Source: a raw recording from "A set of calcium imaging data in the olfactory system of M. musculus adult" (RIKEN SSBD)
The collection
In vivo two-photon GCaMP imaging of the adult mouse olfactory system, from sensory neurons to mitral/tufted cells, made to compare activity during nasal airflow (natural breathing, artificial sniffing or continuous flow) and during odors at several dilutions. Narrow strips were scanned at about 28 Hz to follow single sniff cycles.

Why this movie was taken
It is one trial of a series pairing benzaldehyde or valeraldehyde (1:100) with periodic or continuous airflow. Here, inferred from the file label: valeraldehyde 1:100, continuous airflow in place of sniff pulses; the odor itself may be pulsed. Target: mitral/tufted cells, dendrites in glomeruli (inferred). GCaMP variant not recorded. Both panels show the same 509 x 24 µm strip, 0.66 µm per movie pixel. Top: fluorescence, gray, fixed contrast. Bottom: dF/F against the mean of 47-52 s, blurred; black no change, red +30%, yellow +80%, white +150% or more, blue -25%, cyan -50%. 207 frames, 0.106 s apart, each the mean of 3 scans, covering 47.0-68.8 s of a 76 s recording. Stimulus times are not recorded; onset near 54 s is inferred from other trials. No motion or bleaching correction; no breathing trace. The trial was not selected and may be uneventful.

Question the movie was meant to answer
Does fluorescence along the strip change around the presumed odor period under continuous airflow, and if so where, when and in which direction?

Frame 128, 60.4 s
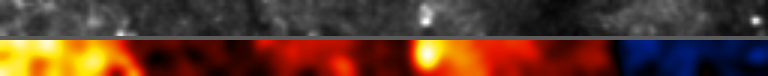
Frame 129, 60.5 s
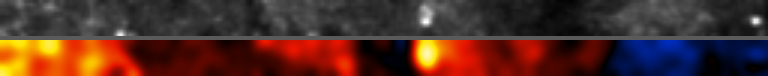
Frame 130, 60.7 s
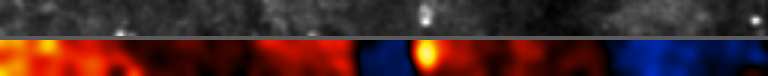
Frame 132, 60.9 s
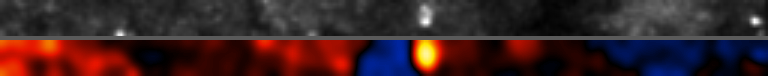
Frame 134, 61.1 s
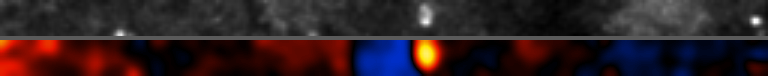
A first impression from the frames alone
A leading odor responder stays below its pre-odor level for over 4 s after the last wave. Seen: after strong excitation the mid-strip tufts cross baseline near 60.5 s, reach about -15% by 61.1-62.6 s and recover smoothly by about 65.4 s, with sharp borders. The gap-side glomerulus just across the seam dips only a few percent, and later. The minimum comes about 2 s after the drive ended, so this is not a passive calcium tail. Known: many olfactory sensory neurons also respond to airflow pressure, and the mechanical and odor responses share transduction machinery. Inference: the odor may adapt the sensory neurons so that they stop answering the continuous airflow, and the fall would then be lost tonic airflow input unmasked by odor offset. Lasting glomerular inhibition or an intrinsic after-hyperpolarization would look the same.

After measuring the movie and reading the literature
After an odor, one glomerulus answers airflow less
For about five seconds after a strong odor ends, one patch of smell-relay neurons in a mouse brain falls below its resting signal, and in the one matching trial with puffed air the same patch also answered the puffs less for a similar time, though the cause was not tested and other patches lost airflow response without dipping as deeply.

What could not be tested comes first. No airflow-off trial and no sensory-axon or glutamate imaging of this glomerulus exist here, so the origin of its resting activity and the site of the loss are untested. All counts refer to one glomerulus in one field.

The dip is real. After ten odor waves in movie 108, mitral/tufted dendrites across 41 µm cross resting level at 60.7 s, bottom out near 62.4 s and recover at 65.6 s; trial 109 repeats this (2 of 2). Motion, bleaching, repeated frames, frame averaging and the excerpt do not explain it. Its depth is uncertain: -15 to -17% with detector offset left in, about -40% in the upper panel.

The first reader guessed that odor stops the sensory neurons answering the airflow. Movies with pulsed airflow allow a partial test. This glomerulus follows clean-air pulses in 2 of 2 such trials. After valeraldehyde (1 trial, 110) its airflow amplitude is roughly halved and returns by about 5 s. The troughs between pulses follow the continuous-flow undershoot closely: deficits of 38 against 37% at 1.5 s, 32 against 32% at 3 s, 21 against 23% at 4 s. After benzaldehyde the glomerulus responds briefly and then drops to about half its display signal (2 of 2 continuous trials); in the one pulsed trial its airflow response is at most 3% of normal from 2 to 12 s after onset, while the right-hand glomerulus still follows the pulses.

Several measurements oppose a simple reading. After valeraldehyde, airflow response fell in 20 of 20 airflow-responsive tiles, by 25-76%; 38% in this glomerulus is ordinary, and fractional loss does not predict dip depth (rho -0.16). The right glomerulus loses more in absolute terms but dips less. The gap-side glomerulus loses most and hardly dips; after benzaldehyde it loses airflow response while strongly brightened. Airflow amplitude also recovers faster than the tonic level. Airflow loss alone therefore does not explain which glomerulus dips.

Loss of excitatory drive remains my preferred account (60%), with sensory-neuron adaptation at 40%. Lasting local inhibition is a serious rival (30%), since only mitral/tufted calcium is visible. After-hyperpolarization is less likely, as more strongly excited neighbours barely undershoot. Nearest opened work, PMC8059884, links mitral/tufted suppression to reduced glutamate; basal activity and continuous firing under steady airflow are documented. What is left as new is the paired fall and recovery of tonic level and airflow response. I found no open paper reporting it, but the likely source, Iwata et al. 2017, was unavailable and may show these traces.

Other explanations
(a) Lasting glomerular or granule-cell inhibition, about 30%. For: reduces tonic signal and airflow response alike, and airflow loss after valeraldehyde is strip-wide, as shared inhibition could give. Against: benzaldehyde silencing is near total and stable for over 10 s; published glutamate imaging finds M/T suppression nearly always accompanied by glutamate suppression (PMC8059884).
(b) Intrinsic after-hyperpolarization, about 10%. For: follows strong calcium entry. Against: LEFT and GAP were excited more (+505% and +328% versus +151%) yet barely undershoot at 61-63 s.
(c) Loss of spontaneous or ambient-odor OSN firing rather than airflow-driven firing; part of the 60%, not separable without an airflow-off trial.
(d) Residual odor inhibiting receptors or blocking OSNs by depolarization; also within the 60%, plausible for benzaldehyde, untested.
(e) A real change in the airflow itself after odor offset in 110, since all airflow tiles lose response. Against: MID recovers to 97-99% by 5-5.5 s while GAP stays near 30%; it would not explain MID silence in 106 while RIGHT still follows. Flow was not recorded.
(f) Motion, focus, bleaching or display artefact, below 3%.

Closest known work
Nearest opened: PMC8059884 (passages read). Same: M/T calcium suppression usually comes with glutamate suppression below baseline, attributed possibly to OSN adaptation, receptor inhibition or less external tufted drive. Left as new: the paired fall and recovery, after odor, of tonic level and airflow-pulse response in one glomerulus.
PMC13116878 (passages read): basal glomerular calcium depends on OSN firing and falls on nostril plugging. Different: no odor-induced loss.
PMC3027679 (passages read): M/T airflow responses; says continuous airflow makes mitral cells fire continuously. Different: passages read do not cover post-odor loss.
PMC5719977 (passages read): mitral cells adapt to continuous odor. Different: no airflow or undershoot in passages read.
PMC7335155 (passages read): odor antagonism in OSNs. Different: mixtures, not after-effects.
PMC6597857 (passages searched): nothing matching returned.
PMC4463813 (abstract only): mitral after-hyperpolarization, a rival.

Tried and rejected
Motion: shifts 0 to -1 px in 108 and 109; larger shifts in other movies coincide with large changes of the profile itself and were not used. Bleaching and repeated frames rejected. Rejected: that airflow sensitivity or fractional airflow loss sets dip depth. Rejected: that losing airflow response always means lower fluorescence (benzaldehyde remaining amplitude versus dF/F, rho -0.01 in airflow tiles). Exponential fits of recovery were uninformative. The first kymograph was plotted left-right reversed and redone.

